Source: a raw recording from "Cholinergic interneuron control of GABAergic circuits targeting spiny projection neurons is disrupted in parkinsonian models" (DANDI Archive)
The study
The authors use brain slices from control and Parkinson's-model mice to ask how acetylcholine from cholinergic interneurons acts on the GABAergic interneurons that regulate spiny projection neurons, and whether this differs in the models.

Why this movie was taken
It is one of many repeated trials measuring electrically evoked acetylcholine release in the two groups. This is a Parkinson's-model mouse (male C57BL/6, dopamine depletion; mouse 2, slice 2, field 1, trial 2), with no drug indicated. A 280 µm sagittal slice of striatum is imaged by two-photon microscopy at 920 nm. GRAB-ACh3.0 is a membrane sensor that brightens on binding extracellular acetylcholine. Left: fluorescence, fixed contrast. Right: dF/F against the 3 s before the pulse, -20% (black) to +150% (white). The field is a disc 50 µm across; black corners and central dot are unscanned. It runs from 0 to 8.785 s, 172 frames, about 0.05 s apart. One electrical pulse is logged at 4.95 s, from an electrode outside the field. Frames are smoothed over three in time and also in space, blurring onset and fine detail; flicker is photon noise. Motion and bleaching are uncorrected; the view may be rotated or mirrored.

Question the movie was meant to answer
Does sensor fluorescence change around the pulse, and if so when, where, how strongly and for how long?

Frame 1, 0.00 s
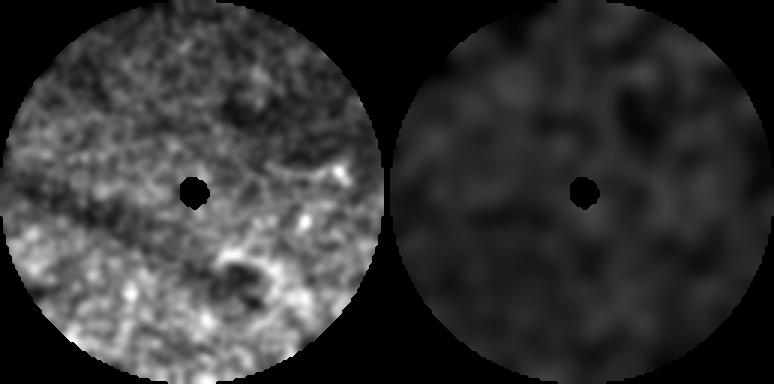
The striatal neuropil here is at rest, about five seconds before the pulse, and GRAB-ACh3.0 reports no acetylcholine transient: dF/F sits near zero across the field, with shallow patches that photon noise can explain. Sensor-bearing membranes form a dense, finely grained mesh, probably tightly packed dendrites, spines and axons. A dark hollow with a bright partial rim, below the centre, is probably a cell body whose interior lacks the membrane sensor; the dark oblique band may be an unlabelled process, fibre bundle or small vessel. Resting brightness varies with sensor expression and depth as well as acetylcholine, so brighter neuropil need not hold more transmitter.

In striatum generally, sparse cholinergic interneurons supply most of the acetylcholine through very dense axonal arbors. Many fire spontaneously even in slices, while acetylcholinesterase clears the transmitter quickly. Acetylcholine excites several GABAergic interneuron types through nicotinic receptors, and these in turn inhibit spiny projection neurons. Dopamine normally restrains cholinergic interneurons through D2 receptors, so its depletion could alter release. The single pulse should excite cholinergic axons, directly or through local circuitry, testing how much acetylcholine this dopamine-depleted tissue releases and how long the sensor signal lasts. This trial alone cannot show a difference from control.

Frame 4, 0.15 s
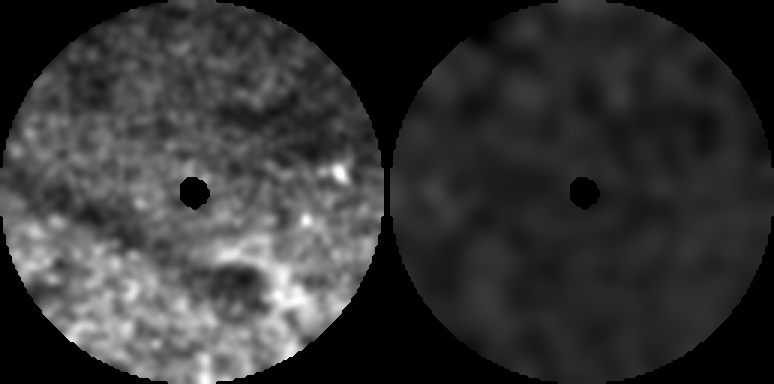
The tissue stays at rest, and no acetylcholine transient appears: GRAB-ACh3.0 dF/F lies only about 5% above the later pre-pulse baseline across the disc, and its faint patches change place without growing or spreading. A small, even offset of this kind fits sensor that has yet to bleach better than release. Any ongoing release from spontaneously active cholinergic axons is therefore too small, too brief or too steady to stand out here. Because dF/F is measured against the later pre-pulse baseline, it cannot reveal how much acetylcholine is present tonically.

The membranes do look slightly different. The thin process leading to the bright spot at the edge of the dim neuropil fades, while the hollow of the probable cell body becomes broader and smoother inside. Cells would hardly remodel this way within 0.15 s. The first scan has no earlier one to average with and is noisier, so photon noise is the simplest explanation for these differences and for the darker dF/F patch in that frame; nothing here requires the tissue to have moved.

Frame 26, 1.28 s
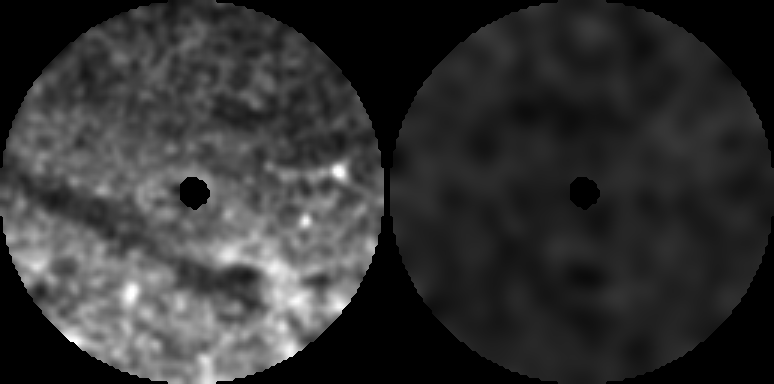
The striatal neuropil remains at rest, with no acetylcholine transient: over this second GRAB-ACh3.0 dF/F falls only slightly, from about 4-5% to about 2% above the pre-pulse baseline, and its faint patches appear and vanish between frames without spreading or persisting. Spontaneous firing of cholinergic axons, if it continues in this slice, therefore produces no release large or synchronous enough to stand out. The fall is smooth and shared by the whole field, so bleaching of the sensor probably explains it, although a slow drop in ambient acetylcholine would look the same.

The thin process leading to the bright spot repeatedly fades and returns, so its earlier dimming is better explained by photon noise or slight focal jitter than by a lasting change. The hollow of the probable cell body now looks flatter and joins the dark band more clearly, with a small dF/F dip at their junction. Slight tissue movement or noise is likelier than a local fall in acetylcholine.

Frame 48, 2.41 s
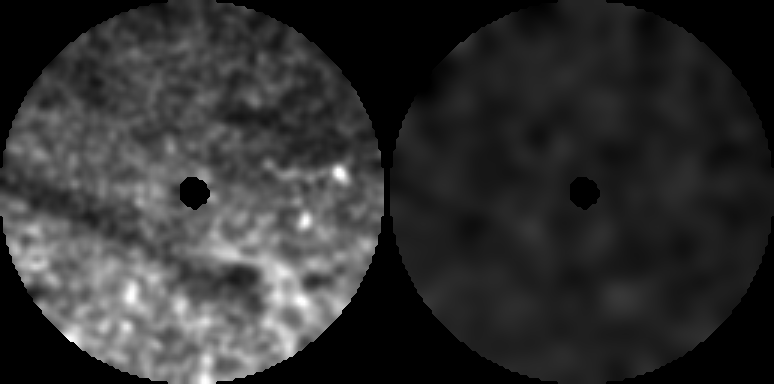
The striatal tissue is still at rest, with no acetylcholine transient: GRAB-ACh3.0 dF/F stays near zero, and no patch grows, spreads or persists. Darker dF/F patches come and go mainly in the dimmest neuropil, where few sensor photons make the ratio noisy, so they probably do not mark local falls in acetylcholine. From about 1.95 s these frames belong to the baseline itself, so a near-zero average is partly built in, though a brief release event should still stand out. None does, which suggests that any spontaneous cholinergic firing is not synchronous enough here to produce a visible wave before the pulse.

The hollow of the probable cell body alternates between rounder and flatter while its bright rim stays in place. Its flattening and clearer link to the dark band, noted at 1.28 s, were therefore not a lasting change; noise or slight focal jitter explains them better than any change in the cell.

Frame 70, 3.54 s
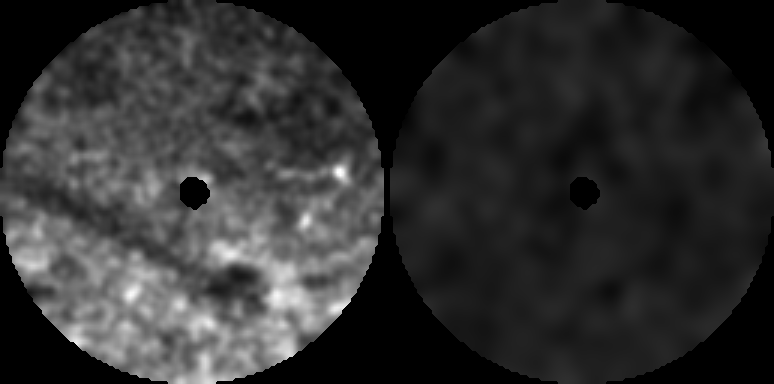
The striatal neuropil is still at rest, about 1.4 s before the pulse, and shows no acetylcholine transient: GRAB-ACh3.0 dF/F stays near zero, and its faint patches change place from frame to frame without spreading or persisting. Cholinergic axons may still be firing out of step, with their release blending into a steady level that this baseline-normalised measure hides. The quiet also gives a useful reference: a field-wide rise after the pulse that clearly exceeds this flicker could not easily be put down to ongoing fluctuations.

The hollow of the probable cell body looks broadest and roundest near 2.62 s, then narrows and widens again within a few scans, and is flatter now. The bright spots and dark band meanwhile hold their positions, so there is little sideways drift. Changes this short-lived need nothing more than photon noise, though slight movement in depth is not excluded; swelling and recovery of the cell this quickly is unlikely.

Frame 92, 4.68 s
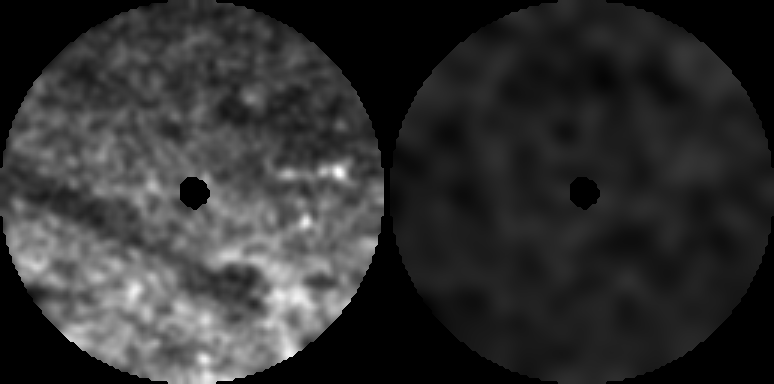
The striatal neuropil is still at rest about 0.27 s before the pulse, and GRAB-ACh3.0 still reports no acetylcholine transient. Its dF/F stays near zero, and the slightly stronger patches in the dim neuropil move or vanish between frames, as photon noise would, rather than growing from a fixed release site. This tissue therefore goes into the pulse without a visible wave of spontaneous release under way. That matters because, in striatum generally, recent release can depress the next response through muscarinic autoreceptors on cholinergic terminals; steady, unsynchronised release could still engage them unseen here.

The thin process beside the bright spot now looks brighter and more continuous, but its dF/F shows no matching, lasting rise, so local acetylcholine release is unlikely. The hollow of the probable cell body again varies between rounder and flatter without a trend, consistent with the noise and slight focal jitter already suggested.

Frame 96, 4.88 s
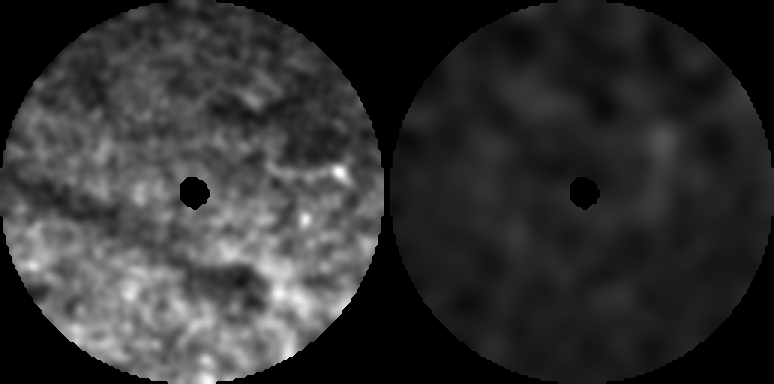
The striatal neuropil is at the edge of the stimulus, labelled about 0.07 s before the logged pulse, and GRAB-ACh3.0 reports no field-wide acetylcholine transient. The tissue between the disc's centre and its rim has nevertheless begun to brighten, by about 6% on average, while the outer margin stays at baseline. The rise is strongest in a short streak next to and across the thin process, where dF/F reaches about 34%, above any patch in the preceding 3 s, with a weaker patch elsewhere in the dim neuropil. Averaging over three frames mixes in the next scan, during which the pulse falls, so this is better read as the first trace of evoked release than as photon noise alone. It cannot show spontaneous release before the stimulus.

The thin process also looks more continuous and the dark band less distinct along its middle, probably through noise or slight focal jitter rather than a change in the cells.

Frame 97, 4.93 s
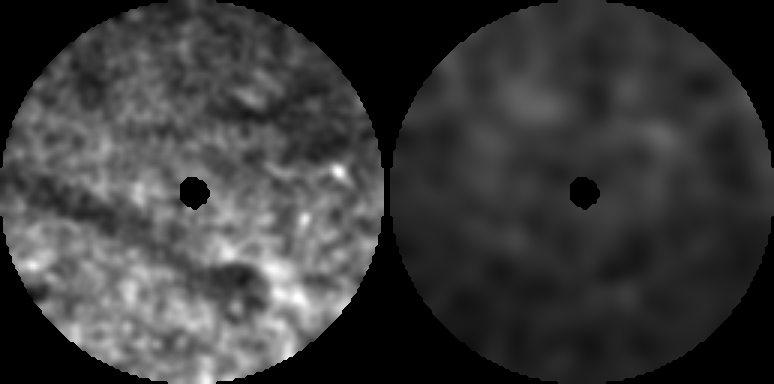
Cholinergic axons have probably begun to release acetylcholine in response to the pulse: GRAB-ACh3.0 dF/F now rises across much of the dimmer neuropil at once, unlike the earlier scattered flicker, and averages about 11% over the field. The weak patch there has grown to perhaps 40% above baseline, while the streak by the thin process persists and is about as strong. The brighter neuropil around the probable cell body has risen much less, by about 5%. The label precedes the logged pulse by about 0.02 s, but each scan lasts about 0.05 s and averaging draws in the following one, so this does not show release before stimulation.

This growth makes evoked release likelier than noise for the faint signal at 4.88 s. The uneven rise may reflect local axon density or recruitment, but low resting fluorescence also inflates dF/F, and the patches are still noisy. Inner tissue leads the outer margin, which is probably a matter of scan order: each part of the disc is sampled at a different moment, and the pulse falls within this scan. The patches therefore cannot be called release sites, nor does their order establish a direction of spread.

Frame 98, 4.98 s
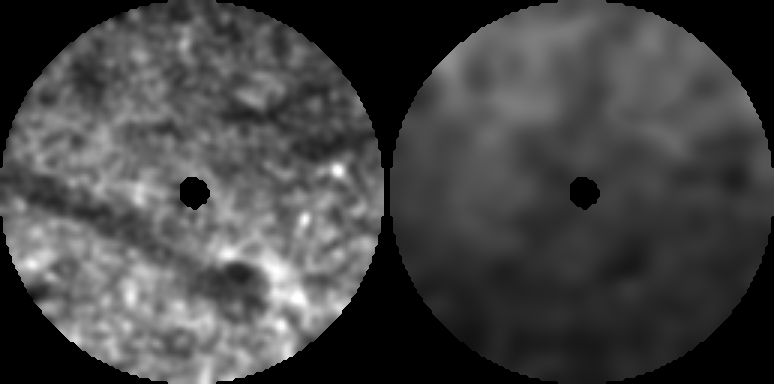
Evoked acetylcholine release is now clear: GRAB-ACh3.0 dF/F has risen across the whole dim half of the field within about 0.05 s, well beyond the pre-pulse flicker. The patch that stood out at 4.93 s has merged into a broad rise averaging about 45% along the outer dim neuropil and exceeding 60% in places, and the streak by the thin process persists within it. A single site feeding the field by diffusion would be expected to show an expanding front, so near-simultaneous release from many cholinergic axon varicosities is likelier, with diffusion and sensor binding blurring them together.

The rise fades toward the probable cell body, where the surrounding neuropil reaches only about 8%, small but clearly above baseline. Low resting fluorescence cannot be the whole reason, because the fluorescence gained is itself several times larger in the dim neuropil than in the brightest tissue. Axon recruitment, perhaps stronger nearer the electrode, or local axon density may differ. The tissue does shift sideways at the pulse, but by less than 0.1 µm, far too little to explain so broad a rise.

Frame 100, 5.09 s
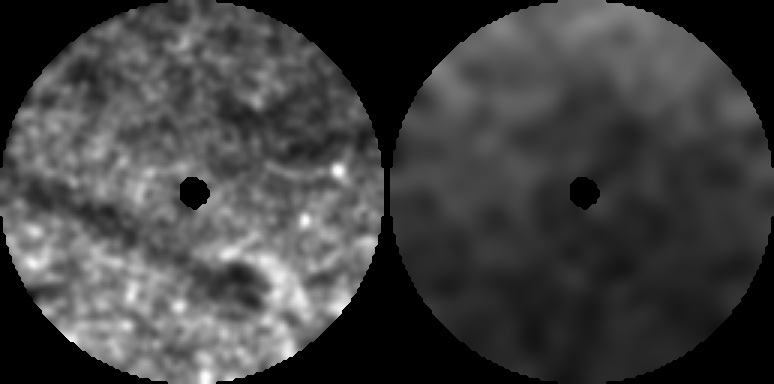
The acetylcholine response has peaked and is already waning. At 5.03 s, GRAB-ACh3.0 dF/F reaches nearly 60% on average along the outer dim neuropil, and perhaps 75-80% in places, while the tissue nearer the disc's centre starts to dim. By 5.09 s every region is falling and the margin, where the response was largest, keeps the most signal. The neuropil around the probable cell body rose and fell in step at less than 10%, so the tissue there responds weakly rather than late.

This pattern fits a brief burst of release followed by acetylcholinesterase clearance, with the margin probably nearer the more strongly recruited axons. The centre's earlier peak is probably a matter of scan order within each 0.05 s scan, as at onset, rather than an outward movement of transmitter, and no wave travels inward either. The fall is quick for this sensor, whose reported switch-off takes 0.9-3.7 s (PMC9363114). Noise does not account for it, since the decline is smooth over thousands of averaged points.

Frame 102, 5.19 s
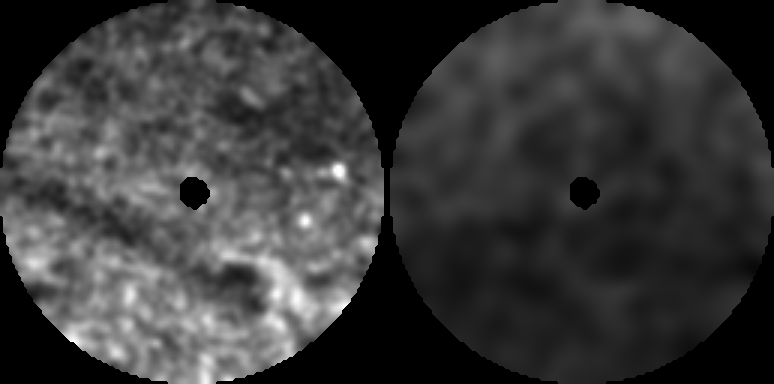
Acetylcholine is now being cleared across the responding neuropil, and no further release is evident to offset it. GRAB-ACh3.0 dF/F falls in both scans, from nearly 50% to about 30% along the outer margin, and the inner neuropil sinks closer to baseline. The response fades roughly in place, at a similar proportional rate in strongly and weakly responding tissue: the margin stays highest and the tissue around the probable cell body is back within a few percent of baseline, so diffusion still carries no visible wave inward. Acetylcholinesterase in the extracellular space probably drives this decline, with dilution by diffusion contributing.

The signal at the margin loses about 40% in 0.1 s, a half-time near 0.15 s and much faster than the sensor's reported off-rate, so the kinetics remain puzzling. Focal jitter is a weak explanation, because the thin process fades to beads while dF/F keeps falling smoothly over a broad area. The remaining signal may be lingering transmitter or sensor that has yet to unbind it.

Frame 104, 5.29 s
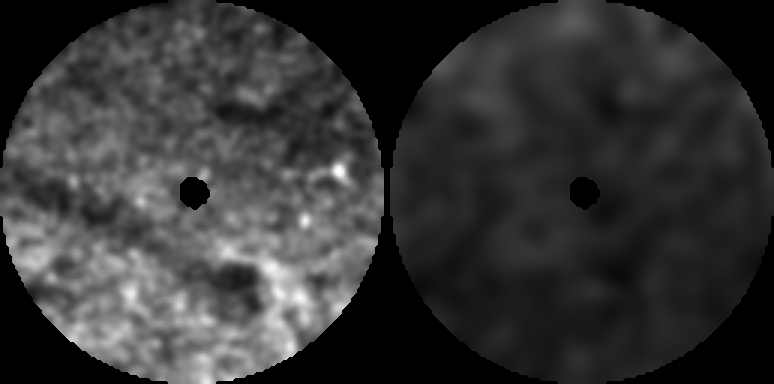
Acetylcholine clearance is nearly complete across much of the responding neuropil, about 0.34 s after the pulse. GRAB-ACh3.0 dF/F in the inner tissue has sunk almost to the level around the probable cell body, with the remaining differences close to pre-pulse flicker. Along the outer margin the signal shrinks to separate patches, mostly around 20% and perhaps 30% at the very edge. The last residue thus lies where the response was strongest, as expected if release was greatest there and the signal decayed in place. These patches shift between scans, so they do not identify lasting release sites.

The margin seems to lose less per scan than just after the peak, as a roughly exponential decline would: acetylcholinesterase and diffusion remove free transmitter while sensor molecules unbind. No second rise appears, so a later wave of cholinergic firing is not evident. GABAergic interneurons here would probably have received only a brief cholinergic signal, but their responses are not measured.

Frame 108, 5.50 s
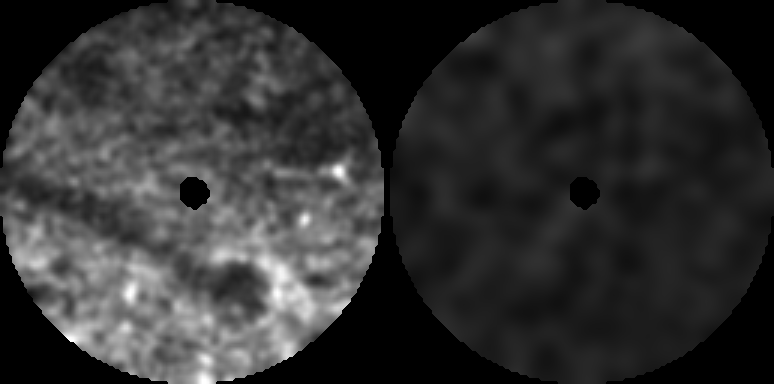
The evoked acetylcholine signal has all but ended, about 0.55 s after the pulse. GRAB-ACh3.0 dF/F along the outer margin sinks from patches of about 20-30% through 5.34 s to faint, shifting traces by 5.45-5.50 s, perhaps 5-10% and hard to tell from pre-pulse flicker. The last decline is slow and stays in place, which supports clearance by acetylcholinesterase and diffusion, with sensor unbinding, rather than transmitter spreading inward. Because the sensor must unbind before it dims, free acetylcholine probably fell sooner. Warmer tissue than in the sensor's published calibrations could explain the puzzlingly quick decay, but the bath temperature is not given. The tissue is still displaced sideways by just under 0.1 µm, much as it was at the pulse, so the vanished signal did not come from that movement.

In other work, cholinergic interneurons in slices can pause after even a single evoked spike (PMC12187130). No sustained field-wide dip below baseline appears here, although a small fall in ambient transmitter could be missed. The probable cell body's hollow rounds and the thin process sharpens again, as before the pulse, so neither suggests a cellular response.

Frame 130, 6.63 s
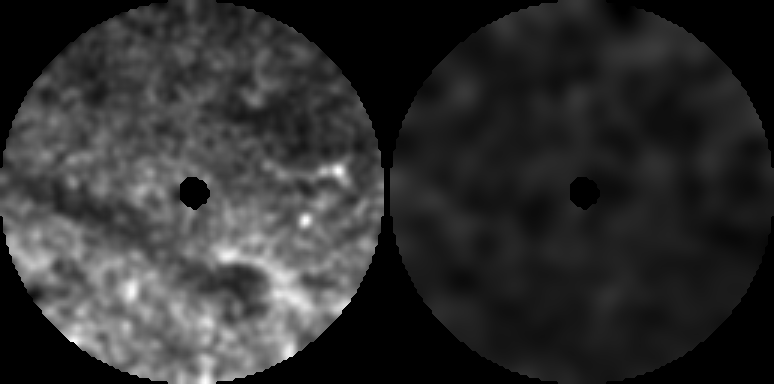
The striatal neuropil has returned to rest, and nothing suggests a second wave of acetylcholine release up to about 1.7 s after the pulse. GRAB-ACh3.0 dF/F lies within about 2% of zero across the disc. The faint traces left along the outer margin at 5.50 s give way to patches that move or vanish between frames, much as before stimulation. The single pulse therefore evoked one brief response, with no visible sustained release or rebound burst from cholinergic axons.

Small dark patches appear in the dim neuropil between about 5.86 and 6.42 s, but they change place and do not merge into a deeper field-wide dip. Photon noise explains them better than a pause in cholinergic firing. The whole field does settle 1-2% below the baseline average, but this continues the gentle decline seen before the pulse, probably sensor bleaching, so it is not evidence of a pause; a modest local fall in ambient transmitter could still be hidden. The small sideways shift that came with the pulse has largely relaxed, so the tissue has not moved lastingly. The hollow of the probable cell body still varies between rounder and flatter without a trend.

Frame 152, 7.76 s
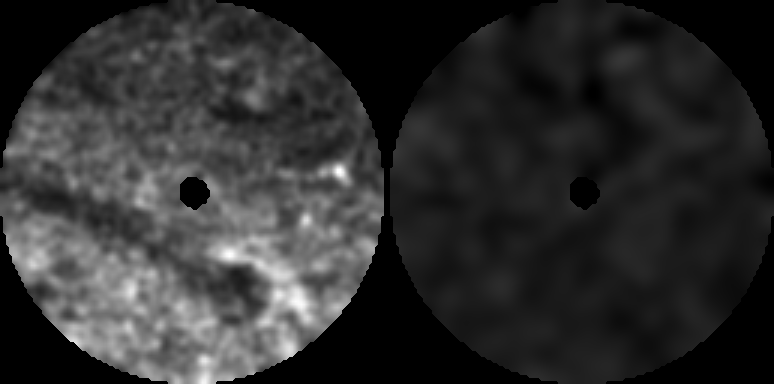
The striatal neuropil stays at rest to about 2.8 s after the pulse, and GRAB-ACh3.0 reports no further acetylcholine transient: dF/F remains near zero across the disc. The single pulse has therefore left no visible after-effect on overall acetylcholine. Cholinergic axons have probably returned to weak or unsynchronised release, but recovery of their capacity to release is untested, because autoreceptor depression or vesicle depletion would show only with a second pulse.

Small dips still come and go in the dim neuropil, including tissue that responded, so their location alone would not exclude a local pause in release. Their changing positions, with faint bright patches beside them and similar flicker before the pulse, still favour photon noise. The dark band now joins the hollow of the probable cell body more clearly, but this link also varied before stimulation and gives no evidence of a delayed cellular response.

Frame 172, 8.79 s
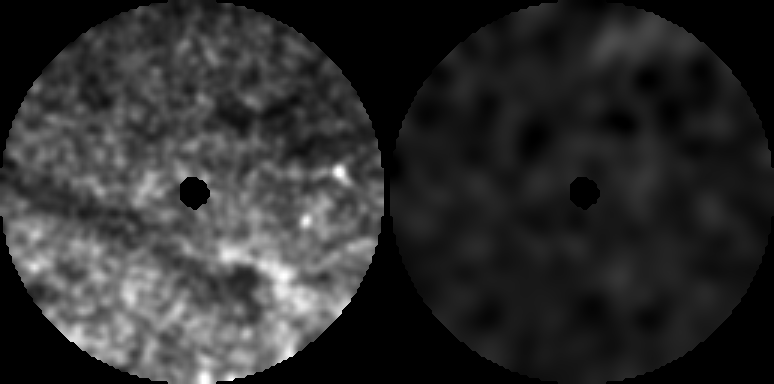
The striatal neuropil stays at rest to the end of the recording, about 3.8 s after the pulse, with no second acetylcholine transient. GRAB-ACh3.0 dF/F remains near zero to 8.63 s. In the last scan, a patch along the outer margin rises to perhaps 15-20%, where evoked release had been strong, but dips deepen across the field at the same moment. Both brightening and dimming fit photon noise better than release, particularly as the final scan has no following one to average with. A faint curved process beside the probable cell body also stands out only there, so growth is not implied.

Overall, this dopamine-depleted tissue answered one pulse with a brief, uneven acetylcholine rise, peaking near 60% within about 0.1 s and mostly gone by 0.5 s. Synchronous axonal release followed by acetylcholinesterase clearance probably explains it. Whether dopamine loss altered its size or duration requires control slices and repeated trials.

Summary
Striatal cholinergic interneurons release acetylcholine from dense axonal arbors. In other work, acetylcholinesterase clears it quickly, and nicotinic receptors pass the signal to GABAergic interneurons that inhibit spiny projection neurons. Here GRAB-ACh3.0 on neuropil membranes reported only the acetylcholine step.

From 0 to about 4.8 s the dopamine-depleted tissue showed no transient, although steady or unsynchronised release could be hidden. Fluorescence sank by about 6% over the whole recording, probably through bleaching. Around the pulse logged at 4.95 s, acetylcholine rose almost at once across the dimmer neuropil. The signal was broad by 4.98 s and averaged nearly 60% along the outer margin at about 5.03 s, while tissue around the probable cell body rose in step by less than 10%. Near-simultaneous release from many axonal varicosities probably explains this better than diffusion from one site.

The signal fell to about 30% at the margin by 5.19 s, to patches by 5.29 s and nearly to baseline by 5.50 s, probably through enzymatic clearance, diffusion and sensor unbinding. No second transient followed before 8.79 s.

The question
Yes: acetylcholine sensor fluorescence rises around the pulse, and this movie answers that clearly for timing and duration but partly for location and strength. The rise is clear at 4.93-4.98 s, peaks near 5.03 s, decays with a time constant near 0.2 s and is mostly gone by 5.50 s. Frames before 4.88 s and after about 6 s show only flicker on a slow decline. Faint signal at 4.88-4.93 s is probably the first evoked release and cannot be placed before stimulation, because averaging mixes neighbouring scans and the pulse falls within one. Inner tissue leads the rim by up to one scan in this and four other fields, control and model, so that order reflects scanning, not spread. The response is strongest in the dim neuropil, averaging nearly 60% at the margin with patches near 75-80%, and weak around the probable cell body. One trial cannot show a Parkinson's-model effect.

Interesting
1. The response differs across only 50 µm. Axon recruitment or density may vary, or the brighter tissue may hold more unresponsive fluorescence or sensor already occupied by acetylcholine. The gradient is firm, because the fluorescence gained, and not just dF/F, is larger in the dim tissue; its cause is uncertain. Moving the electrode, applying saturating acetylcholine and then a muscarinic antagonist to map sensor range, and staining cholinergic axons would help.

2. The signal halves in about 0.15 s, faster than the sensor's reported switch-off of 0.9-3.7 s (PMC9363114). Strong clearance alone cannot outpace unbinding. Four other fields, control and model, decay with time constants of about 0.2-0.4 s, so noise or movement in this trial is not the cause; temperature, or published values that include slow clearance, are likelier. Confidence in the speed is high, in its cause low. Faster scanning and measured bath temperature would test this; an acetylcholinesterase inhibitor would test clearance.

3. No sustained dip or rebound follows: the field returns to the slow decline expected from before the pulse. Cholinergic interneurons can pause in slices after a single evoked spike (PMC12187130), so a pause may be absent here, or ambient acetylcholine may lie below what this sensor, half-activated only near 2 µM (PMC13174615), resolves. Confidence that firing did not pause is low. Cell-attached recordings from cholinergic interneurons during imaging, with control slices and trial averaging, could separate these.

